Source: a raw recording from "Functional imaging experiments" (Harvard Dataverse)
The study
Two-photon imaging of one mushroom body output neuron type (MBON03, MBON04 or MBON22) in 27 tethered flies, single- or group-housed (inferred from file labels). Each has five 5-minute trials: alone, before, during, and 1 h and 2 h after a second fly enters the arena. The collection allows activity to be compared across social situations and housing.

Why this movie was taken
It is the first, alone trial, the fly's own control, 10 min after mounting. A head-fixed adult female Drosophila, group-housed (inferred from "gro"), stands on an air-supported ball; MBON04 (beta'2mp-bilateral) neurites express GCaMP6s and tdTomato. Three panels show one field: top, GCaMP6s (green, calcium); middle, GCaMP6s dF/F, black (0 or less) through purple and orange to pale yellow (2 or more), F0 being each pixel's 20th percentile, dim pixels damped; bottom, tdTomato (magenta, calcium-insensitive). Single plane, 0.311 µm/pixel, orientation unknown. 300 frames, 1.00 s apart, 0 to 300.6 s, each averaging 8 raw frames, so faster events are blurred. Aligned on tdTomato and smoothed; edges may be reflection-filled. Focal drift, deformation and bleaching are uncorrected: changes shared with tdTomato may not be calcium. No timed stimulus; walking is not shown. The authors excluded the first minute because laser onset appeared to affect fluorescence.

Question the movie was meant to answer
Does calcium in MBON04 neurites change over five minutes in a fly alone, and if so, when, where, and independently of tdTomato?

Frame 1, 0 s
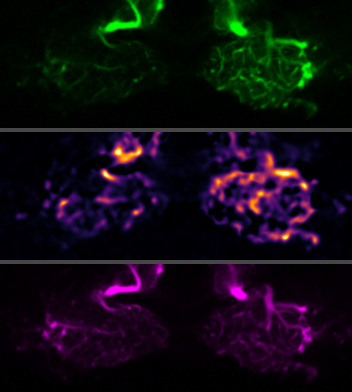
MBON04 neurons collect the output of the mushroom body, the insect centre for associative learning. From other work, their dendrites in the beta'2mp compartment receive cholinergic input from Kenyon cells, local dopamine tunes those synapses, and the MBONs release glutamate onto downstream circuits that bias approach or avoidance. As the type name implies, each cell serves both hemispheres. This trial asks how much their calcium fluctuates when the fly has no companion, the baseline for the later social trials.

Two fine neurite meshworks flank the midline, each near thick processes that probably are main neurites or axon trunks; the plane alone does not separate dendrite from axon. Calcium already appears to be above each pixel's low baseline, most extensively through one meshwork and its adjoining branches, while the other shows scattered patches and one strong stretch of thick neurite. tdTomato fills both meshworks at more similar levels, so the stronger GCaMP6s on one side is not simply more neurite in focus. It could reflect higher calcium there, or unequal reporter expression. One frame cannot show whether activity is rising or falling, and laser onset may itself contribute in this first minute, through the light-sensing system or the fluorophores.

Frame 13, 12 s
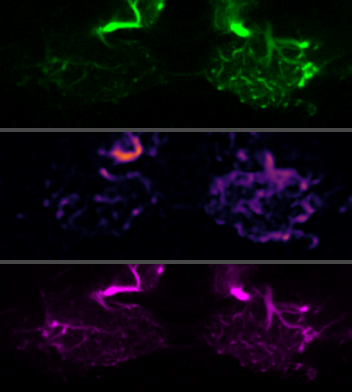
Calcium in the MBON04 neurites probably rises briefly in both meshworks and then falls back, most likely as a response to the start of laser scanning. In the more active meshwork, dF/F peaks near 2 s, drops by 6 s, eases to 10 s and is lower still by 12 s. Total GCaMP6s falls by about a fifth there and by more than a quarter in the other meshwork. Fine neurites and adjoining thick branches dim together, which suggests a change in firing across the arbor rather than at a few synapses. The decline outlasts the usual GCaMP6s decay after a brief burst, so firing probably wanes gradually while pumps and exchangers clear calcium.

tdTomato loses only about 5 to 7% in the same time, and the brightest thick processes outside the meshworks change little, favouring a real calcium fall over simple bleaching. However, some branches change shape in both channels, and a fine process crossing the midline comes into view in both, so the focal plane has shifted and contributes to local differences. That process fits the cells' bilateral projection. The same opening peak and fall occur in this fly's four other trials, as expected for a laser-onset response rather than chance activity.

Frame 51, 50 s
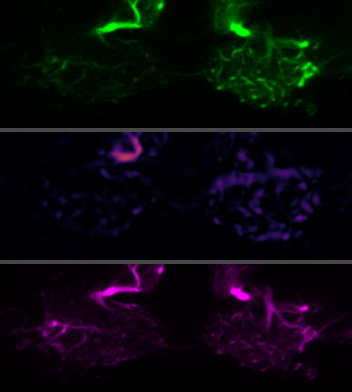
MBON04 calcium probably goes through a second rise, in both meshworks together. GCaMP6s is low at 25 to 30 s, climbs at 31 s, peaks near 35 s and is back down by 44 s, staying low at 50 s. Fine neurites and thicker branches rise and fall together, as expected if Kenyon-cell input or the neurons' own excitability briefly raised firing across the arbors. With no timed stimulus, spontaneous activity or the fly's movement could drive this; laser onset alone explains a second rise less easily.

Tissue movement shapes the dF/F map but does not account for the whole rise. At the peak, the signal breaks into strong stretches beside dark gaps and the midline process fades, so the brain has also changed depth. Yet at 46 to 47 s tdTomato shows nearly the same branches as at 35 s, and GCaMP6s was about 16% higher at 35 s in the brighter meshwork and 12% in the other, against 2 to 5% in tdTomato. The opposite thick neurite does not share the peak; its dF/F lies along the inner edge of its bend and mainly dips when the depth changes, so its earlier "elevation" may be largely displacement.

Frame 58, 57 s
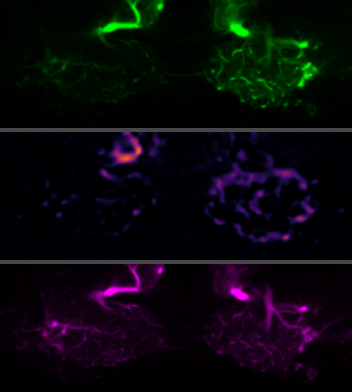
MBON04 shows no convincing calcium event here; firing across the arbors probably stays near a low, steady level. In the brighter meshwork, dF/F rises modestly, dips at 55 s and partly returns by 57 s, while the GCaMP6s image barely changes. A burst spreading through the neuron should raise neighbouring fine branches together. Instead, the increases trace the meshwork's border and scattered short stretches, with dark gaps between them, and the opposite thick neurite again changes mainly along its bend, dipping at the same moment.

Shared small movements of the brain, perhaps from walking or breathing, explain this better than synchronous calcium entry, although weak local activity remains possible. The brighter meshwork's persistent GCaMP6s advantage could reflect tonic calcium or unequal expression; dF/F, scaled to each pixel's own baseline, cannot distinguish them.

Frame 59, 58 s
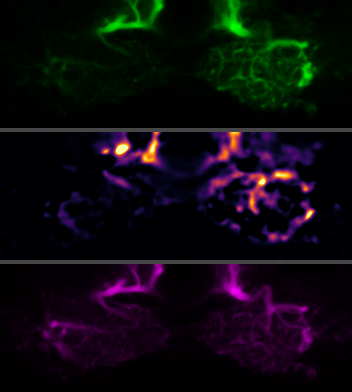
The brain has probably shifted along the imaging axis within about a second, so the sharp dF/F jump is not good evidence that MBON04 fired. On both sides of the midline, thick processes that were bright stubs at 57 s now run on as long trunks, and they do so equally in tdTomato, which cannot respond to calcium. The strongest dF/F sits on these newly focused stretches. Inside the brighter meshwork, a central branch and the upper branch also light up, but tdTomato shows rearranged branches there too, and the lower centre stays dark. The other meshwork's total GCaMP6s hardly changes rather than joining a burst.

A shift this fast, and affecting both hemispheres, suggests the fly moved, perhaps by struggling, stepping or extending its proboscis, rather than slow focal drift. Movement can itself change central neuron activity, so a smaller calcium rise may be hidden here. The shift does reveal anatomy: the stubs were probably cut ends of thick main neurites passing through the plane.

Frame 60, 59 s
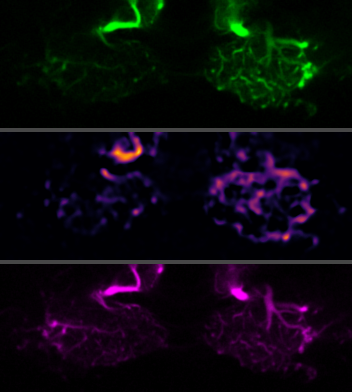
The brain has probably settled most of the way back after its sudden movement, so the fall in dF/F along the thick MBON04 processes says little about firing. The long trunks on both sides of the midline shorten or drop out in GCaMP6s and tdTomato alike within a second, and the strong dF/F they carried at 58 s goes with them. One thick neurite's bend keeps high dF/F, but tdTomato brightens along the same stretch, so sharper focus can explain it.

The meshworks themselves probably gain calcium. Compared with 52 to 57 s, when tdTomato showed much the same branches, total GCaMP6s is about 10 to 14% higher in both meshworks while tdTomato stays within 2%. That fits a small rise shared by the two sides, perhaps tied to the fly's movement, from the low level before the jolt. The dF/F map understates it in the opposite meshwork, where only scattered spots stand out, and overstates it along the border branches of the brighter one, where sharper focus adds to the signal.

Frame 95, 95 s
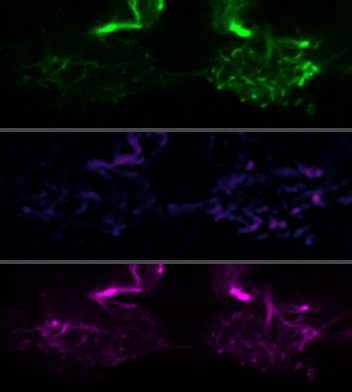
MBON04 calcium probably wanes here from the level reached after the jolt and then partly recovers, while the brain's position sets much of the dF/F map. GCaMP6s stays raised in both meshworks to about 67 s, sinks by 72 to 77 s and recovers in part from 83 s. At 66 and 76 s tdTomato shows nearly the same branches, yet GCaMP6s is about 14% higher at 66 s in the brighter meshwork and 22% higher in the other, against 2 to 4% in tdTomato. A slow change in firing shared across the arbors fits this, now with laser onset a less likely cause.

The branch pattern follows depth instead. At 68 s, near 80 s and again at 95 s the midline process returns in both channels, the border and bend lose dF/F and other short branches gain it, so the brain has moved to another depth each time. The low border dF/F at 95 s is therefore not a calcium fall: total GCaMP6s is then about average in both meshworks. The brighter meshwork remains bright in GCaMP6s even at low dF/F, so its advantage does not depend on these fluctuations.

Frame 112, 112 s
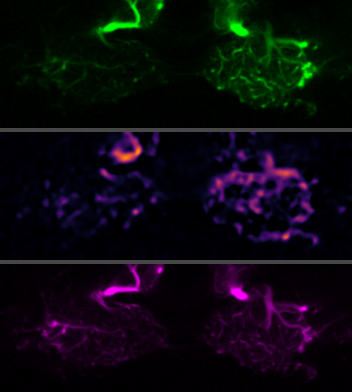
The fly's brain probably moves back and forth through the imaging plane here, and this movement accounts for most of the changing dF/F pattern in MBON04. Two dF/F patterns alternate. At 95 and 103 s, the midline process is in view and one set of short branches is raised. At 98 s and from 106 s onward that process fades, and the bend of the opposite thick neurite rises with the border and upper branches of the brighter meshwork. tdTomato shows matching branch changes. Calcium spreading through the arbor should not raise some branches while lowering their neighbours in this repeatable exchange.

From 106 to 112 s, the second pattern strengthens in place over several seconds. A modest calcium rise probably contributes: total GCaMP6s climbs by about 10% in both meshworks while tdTomato changes by 2% or less. It is small, only 4 to 7% above 99 s at a similar depth, and deeper or shallower displacement would give much of the same map. Body movement or pulsing muscles near the brain could drive the shifts, though neither is visible.

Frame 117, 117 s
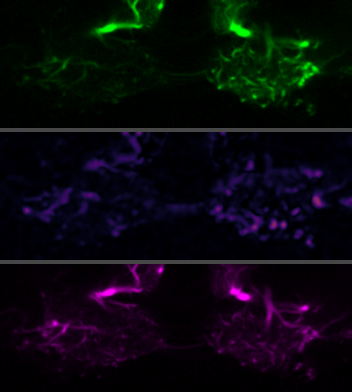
The brain probably eases back to its other depth over about three seconds, so this collapse of dF/F is poor evidence that MBON04 stopped firing. The border-and-bend pattern peaks at 113 s, weakens at 114 s as the midline process faintly reappears, overlaps with the alternate pattern at 115 s, and is largely replaced by 116 to 117 s. As the brighter meshwork's upper branches lose dF/F, its lower short branches and the opposite meshwork's outer branches gain it. tdTomato shows the midline process returning, the thick neurite's bend thinning and the outer branches sharpening.

This graded handover supports the alternating-depth explanation from 112 s. It is slower than the jolt at 58 s, perhaps a posture or muscle-tone change rather than a sudden struggle. A small calcium fall could be hidden in it, particularly at 114 s, when tdTomato changes little. GCaMP6s now hints at two parallel midline fibres, possibly commissural axons from the cells on each side.

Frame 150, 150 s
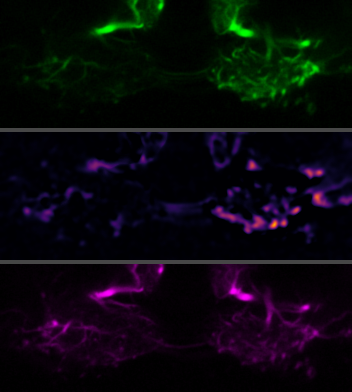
MBON04 probably has a brief calcium rise from about 141 to 147 s, shared by both meshworks, while the brain drifts to one depth and then swings back past its 117 s position. GCaMP6s steps up between 141 and 142 s through fine neurites, border and central trunk alike. At 133 s tdTomato shows nearly the same branches, and by 143 s GCaMP6s is about 10% higher than then in the brighter meshwork and 12% in the other, with tdTomato unchanged. The rise then outlasts a change of depth, since the opposite meshwork is still raised at 147 s under a different set of focused branches. Shared Kenyon-cell input or movement-related excitation could produce it, and by 149 to 150 s it has largely gone.

The dF/F patterns around it are mostly positional. From 123 to 139 s the border-and-bend pattern builds while the midline process fades, and by 145 s the branches in focus closely resemble those at 117 s. At 150 s dF/F is strongest along the lower border and outer branch tips, but the upper and central branches go dark, as shared firing would not predict. tdTomato supports an overshoot: the midline process is clearer and fine branches blur, also in GCaMP6s.

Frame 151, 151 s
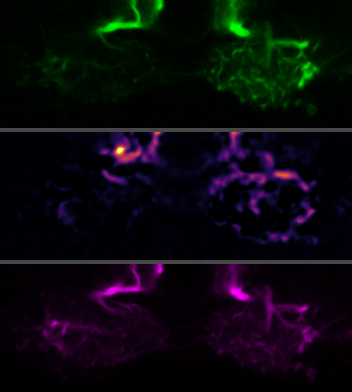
The brain probably jolts back through the imaging plane within about a second, so the dF/F map is replaced without good evidence that MBON04 fired. The lower border and outer branch tips of the brighter meshwork lose most of their dF/F, while its upper border, a central branch and the thick process above gain it. tdTomato reorganises alike: the midline process nearly vanishes, that thick process fills in from an isolated stub to a continuous trunk, and a curved branch emerges below the opposite thick neurite. The strongest dF/F lies along that neurite's upper edge, where it has also shifted sideways.

Timing adds a new argument. GCaMP6s usually takes a second or more to decay, so near-complete loss along the lower border is too abrupt for calcium clearance alone. Total GCaMP6s also stays level in the brighter meshwork and falls by about 5% in the other, as tdTomato does, so the neurites have exchanged places in focus without an overall gain or loss. As at 58 s, the fly probably moved suddenly; any accompanying change in firing is hidden.

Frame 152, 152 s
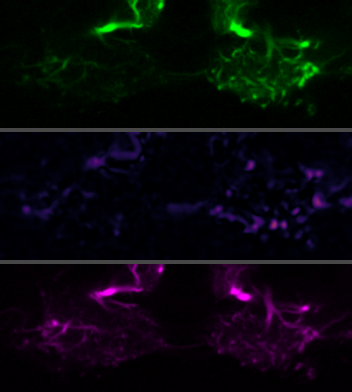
The brain has probably rebounded within about a second to a depth between its 150 s and 151 s positions, so this widespread fall in dF/F is not good evidence that MBON04 went quiet. The midline process linking the two meshworks returns in both channels, while the thick process above the brighter meshwork loses its continuous trunk and is again mostly a bright stub, also in tdTomato. The upper-border and central-branch dF/F vanishes, leaving a weaker form of the 150 s pattern along the lower border, outer tips and midline process.

Total GCaMP6s barely changes in the brighter meshwork even as most of its neurites lose dF/F, so they have probably come back into focus near their usual low level, with no sign of an arbor-wide burst. tdTomato sharpens there too. The out-and-back jolt resembles 58 to 59 s and fits a brief body movement.

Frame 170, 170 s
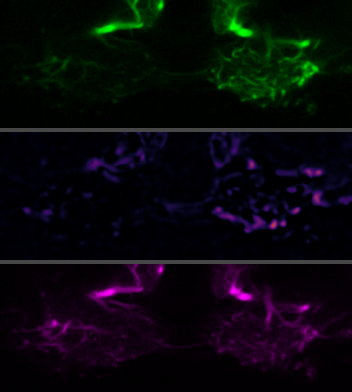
MBON04 shows no calcium event here and is probably at a quiet level, while the brain mostly stays near the depth it rebounded to after the jolt. The same dF/F map dominates: lower border and outer tips of the brighter meshwork, plus the midline process. It strengthens by 155 s, weakens by 161 s, returns at 164 to 167 s and eases by 170 s, while the meshwork's upper and central neurites stay mostly dark. Total GCaMP6s meanwhile sinks slowly in both meshworks, by about 5 to 10%, with less change in tdTomato, so the returning hot spots do not mark bursts. Synaptic drive to the arbors has probably slackened.

One further quick shift interrupts this. At 156 s the midline process fades, the bend and border briefly regain dF/F, and tdTomato rearranges with them before the earlier map returns by 158 to 159 s, probably another small body movement. At 170 s faint dF/F appears in some central branches and beside the opposite thick neurite as the lower border weakens, perhaps a partial move back toward the other depth.

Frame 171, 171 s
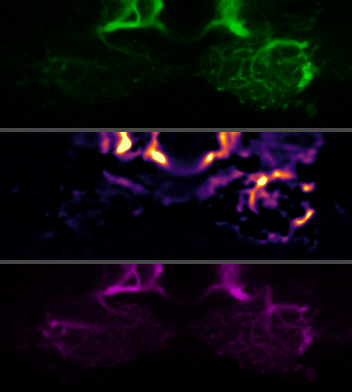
The brain probably jolts again within about a second, reaching a depth at or beyond those of 58 and 151 s, so this strongest dF/F yet is not good evidence that MBON04 fired. The clearest sign is anatomy: from the thick processes on both sides, arms curve toward the midline and nearly meet in a faint arch, in GCaMP6s and tdTomato alike. The lower midline process fades as the arch appears, so the MBON04 population probably crosses the midline at two depths. Because the arch's arms are seldom in focus, their baseline is low and focus alone can drive dF/F to its ceiling.

In the brighter meshwork, the stub becomes a trunk with a descending curved branch, again in both channels, while most of the lower-border dF/F is lost. Total GCaMP6s gains about 6% there although tdTomato slips by 2%, and in the other meshwork GCaMP6s falls by 4% against 14% for tdTomato. A small movement-linked calcium rise is therefore possible, but no earlier moment shares this depth closely enough to test it. A sudden body movement is the likely cause.

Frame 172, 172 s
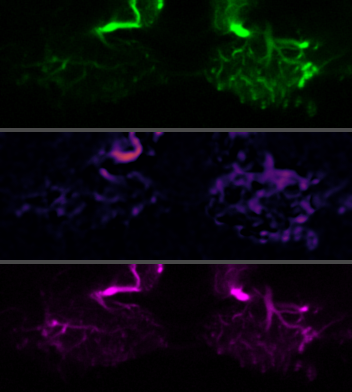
The brain probably springs back within about a second to an intermediate depth, so the collapse of the strongest dF/F reflects neurites leaving focus rather than MBON04 falling silent. The upper arch and its curving arms vanish from GCaMP6s and tdTomato together, and the lower midline process faintly returns without raised dF/F. The opposite thick neurite keeps dF/F along its bend, but tdTomato is brighter there too.

In the brighter meshwork, weak to moderate dF/F now spreads across upper, central and lower-tip neurites, and scattered weak dF/F appears in the opposite one. Compared with 170 s, total GCaMP6s is about 9 to 12% higher on both sides while tdTomato is not comparably brighter, so calcium has probably recovered somewhat from its earlier low, perhaps with the fly's movement. The comparison spans a change of depth, since a forked trunk reaching the outer cluster sharpens in both channels. At moments with similar branches GCaMP6s was about the same, so this is a return to the usual level rather than a burst.

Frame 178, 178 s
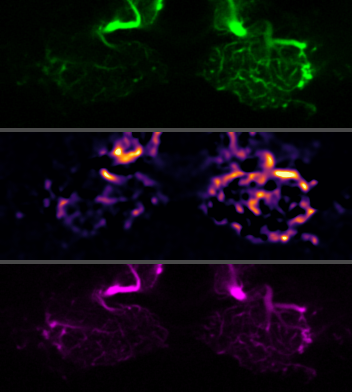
MBON04 calcium probably climbs modestly in both meshworks at 174 to 175 s, and then a step of the brain to another depth makes the later dF/F look stronger than the activity. By 175 s GCaMP6s is about 6% higher than at 172 s in the brighter meshwork and 8% in the other, with 2 to 3% in tdTomato at a similar depth; it dips at 176 s. Recovering synaptic input or excitation linked to the recent jolt could raise both sides together.

Between 176 and 177 s the border-and-bend pattern appears within a second, and it holds at 178 s. In both channels, the forked branch above the brighter meshwork becomes a continuous thick arm reaching its outer cluster, and a thin process emerges at the lower outer corner. Dark gaps lie between the raised stretches, as refocusing predicts. Total GCaMP6s still rises a little further by 178 s with tdTomato level, so calcium may add to the focus change, but only the first seconds of the movie share this depth. The upper arch stays mostly out of view and nothing has rebounded yet, so this is probably a smaller posture shift rather than another out-and-back jolt.

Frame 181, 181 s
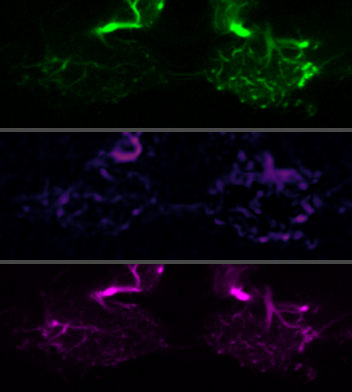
The brain probably eases back through the imaging plane over about three seconds, and a modest calcium decline in MBON04 probably accompanies it. In both channels, the thick arm above the brighter meshwork thins, a lower fork reaching the outer cluster emerges by 179 s, and the midline process returns by 180 to 181 s. The border-and-bend dF/F fades on both sides with no strong alternate pattern replacing it, which fits an intermediate depth like that at 172 s.

Focus explains the pattern, but total GCaMP6s also falls, by about 12% in the brighter meshwork and 7% in the other from 178 to 181 s, while tdTomato stays within 2%. GCaMP6s decay could follow that pace, as if input to both sides were waning. Because tdTomato branches rearrange at the same time, the share due to calcium stays uncertain. The 178 s shift was not a held posture change as I suggested, but a brief excursion with a slow return. The midline process again resolves into roughly parallel fibres, modestly supporting crossing axons from both sides.

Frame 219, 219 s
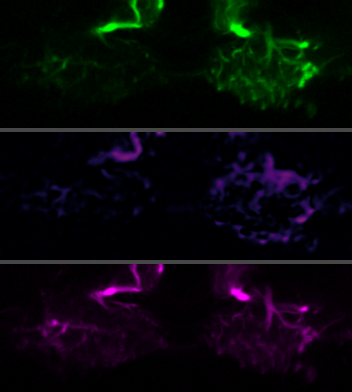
MBON04 probably shows its clearest calcium rise so far, beginning at 195 s and peaking at 196 to 197 s in both meshworks. dF/F is low and patchy at 187 to 194 s, apart from a brief depth shift at 189 to 190 s. GCaMP6s then steps up within about two seconds through the brighter meshwork's trunk, central branches and border, and through most of the opposite meshwork's neurites. At 182 s tdTomato shows nearly the same branches, and GCaMP6s is about 14% higher at 196 s in the brighter meshwork and 19% in the other, with tdTomato unchanged. Shared Kenyon-cell input, or excitation tied to the fly's own movement, could raise both sides together. The level then declines over six to nine seconds and is low by 204 to 205 s, slower than a single brief burst would give, so firing probably tapers. A small brain shift at 195 s coincides with the onset, but refocusing should raise some branches and lower others.

A weaker dF/F pattern returns at 213 to 217 s. tdTomato has moved to another depth by then and GCaMP6s shows little shared gain, so this is mainly refocusing. By 219 s GCaMP6s is low in the opposite meshwork, and fine neurites smear in both channels, so the brain probably moved within that averaged second.

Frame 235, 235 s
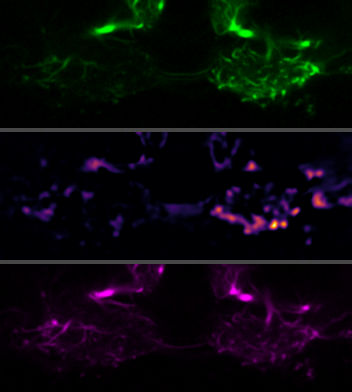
MBON04 probably sustains a bilateral calcium rise for several seconds here, before movement of the brain replaces the map. From 222 to 229 s, GCaMP6s strengthens in the brighter meshwork's trunk, central branches and border, and the opposite meshwork joins broadly by 224 s; both peak near 225 s. At 214 s tdTomato shows similar branches, and GCaMP6s is about 7% higher at 225 s in the brighter meshwork and 21% in the other, against 2 to 4% in tdTomato. Shared input or excitability could be raising firing on both sides, as proposed for 196 s. By 230 to 232 s GCaMP6s falls again on both sides while total tdTomato stays nearly level, at a pace that waning firing and GCaMP6s decay would give; the midline process sharpens meanwhile, so drift to another depth contributes to the changing map.

Between 232 and 235 s the brain clearly shifts. Strong dF/F moves to the lower border and outer tips, much as at 150 s, while the trunk and central branches go dark. In both channels the midline process sharpens and the thick process beside the brighter meshwork gains an ascending branch, so this brightest dF/F is probably newly focused neurites rather than a burst.

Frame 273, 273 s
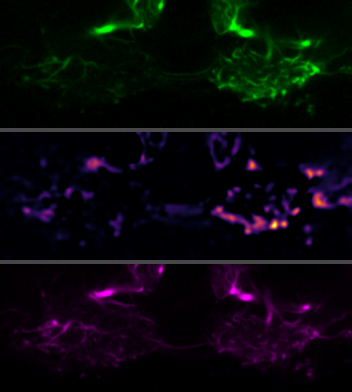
MBON04 probably has two more bilateral calcium rises here, while the brain leaves one resting depth and repeatedly returns to it. The lower-border and outer-tip dF/F of 235 s persists at 241 s, with GCaMP6s low in the opposite meshwork. After a quick brain shift at 244 s, GCaMP6s rises within about a second at 246 s in both meshworks, stays raised to 252 s and drops by 254 s. At 239 s tdTomato shows nearly the same branches, and GCaMP6s is about 15% higher at 249 s in the brighter meshwork and 26% in the other, with tdTomato within 2%. A second rise builds from 260 s and peaks near 269 s, about 11 and 14% above 257 s at the same depth, with tdTomato unchanged. Shared Kenyon-cell drive would raise both sides like this, and walking could supply it: in other imaging, activity across most brain regions follows walking bouts (PMC10168698).

The dF/F map follows position. The lower-border pattern is back at 257 to 258 s and again, almost branch for branch, at 273 s, with the midline process and tdTomato branches restored. By then total GCaMP6s has fallen, so this strong local dF/F marks refocused neurites rather than firing, perhaps as the fly resumed a posture.

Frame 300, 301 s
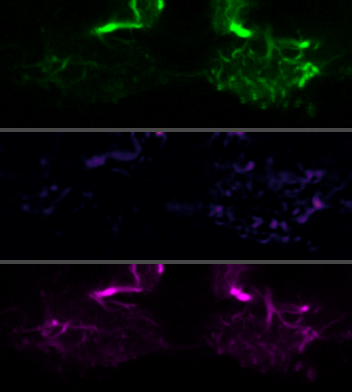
MBON04 probably has one last bilateral calcium rise at 278 to 284 s and ends the trial near its low level. At 277 and 281 s tdTomato shows nearly the same branches, yet GCaMP6s is about 8% higher at 281 s in the brighter meshwork and 17% in the other, with tdTomato within 2%; it has gone by 286 to 288 s. The brain meanwhile holds its recurring resting depth, so the lower-border and outer-tip dF/F weakens at 277 and 288 s and returns at 283 and 292 s, branch for branch. At 283 s calcium and focus probably both contribute, whereas at 292 s the map returns without a shared GCaMP6s gain, so slight sway explains it better.

At 293 s the brain shifts abruptly: the midline process fades, upper branches gain dF/F and tdTomato rearranges. The resting map partly returns at 297 to 298 s, and by 301 s only faint, scattered dF/F remains. In both channels the midline process weakens, fine neurites blur and a forked trunk reaches the outer cluster, so much of this final fall is refocusing, although GCaMP6s is also low in the opposite meshwork.

GCaMP6s persists throughout, compatible with steady low activity or simply reporter expression. This alone baseline therefore contains repeated modest calcium rises under a dF/F map dominated by movement.

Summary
MBON04 neurons read out the mushroom body. From other work, their sparse beta'2mp dendrites sum cholinergic Kenyon-cell input under dopamine control, and their dense bilateral axons (PMC4273437) release glutamate that biases approach or avoidance. Two neurite meshworks, one per hemisphere, kept measurable GCaMP6s for five minutes. A broad opening elevation peaked near 2 s and faded by about 12 s; it recurs in this fly's other four trials, so laser onset probably causes it. Afterwards GCaMP6s rose modestly and briefly in both meshworks together, most clearly near 35, 142, 196, 225, 249, 269 and 281 s, and less sharply at 59 to 67 and 174 to 178 s. Brain movement nevertheless set the dF/F hot spots: jolts at 58, 151, 156, 171, 244 and 293 s, and slower shifts between, brought different neurites into focus in GCaMP6s and tdTomato together. By 301 s dF/F was faint.

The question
Probably yes, modestly. At moments when tdTomato shows nearly the same branches, GCaMP6s differs by about 7 to 20% in both meshworks while tdTomato usually differs by 2% or less. At 196 against 182 s it is 14% higher in one meshwork and 19% in the other; at 269 against 257 s, 11% and 14%. Most neurites rise together, whereas jolts such as 58 and 151 s raise some and lower others in both channels. The rises last roughly 4 to 10 s, with no regular rhythm, and the brightest thick processes hardly join in, though their display is partly clipped. The strongest dF/F, at 171 and 178 s and on the lower border at 235, 273 and 292 s, is mainly refocusing. Small undetected displacement is not wholly excluded, and walking was not shown, so the cause of the rises is open.

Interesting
The two meshworks' GCaMP6s fluctuates in step even after allowing for focus (correlation about 0.7), suggesting shared input or a bilateral cell's activity reaching both sides. Walking could be the driver, since it raises activity across most brain regions in other work (PMC10168698). I am fairly confident of the shared rises, not their cause. Simultaneous ball-tracking would test it.

One meshwork stays brighter in GCaMP6s although tdTomato is similar on both sides. The weaker side keeps about a quarter of the stronger side's GCaMP6s in all five trials of this fly, which favours unequal reporter expression over a changing tonic calcium level. Saturating calcium at the end, or antibody staining against GCaMP, would separate them.

The brain returns to recurring depths, suggesting repeated postures plus brief body movements. I am confident about displacement and unsure of its source. Volumetric imaging with synchronised video of legs, proboscis and abdomen could identify it.

Neurites cross the midline at two depths, a lower process (clear at 150, 235 and 273 s) and an upper arch at 171 s. They may be separate routes for bilateral output or branches from different cells. I am fairly confident of two crossings, not their identity. Single-cell labelling or connectome tracing could test this.

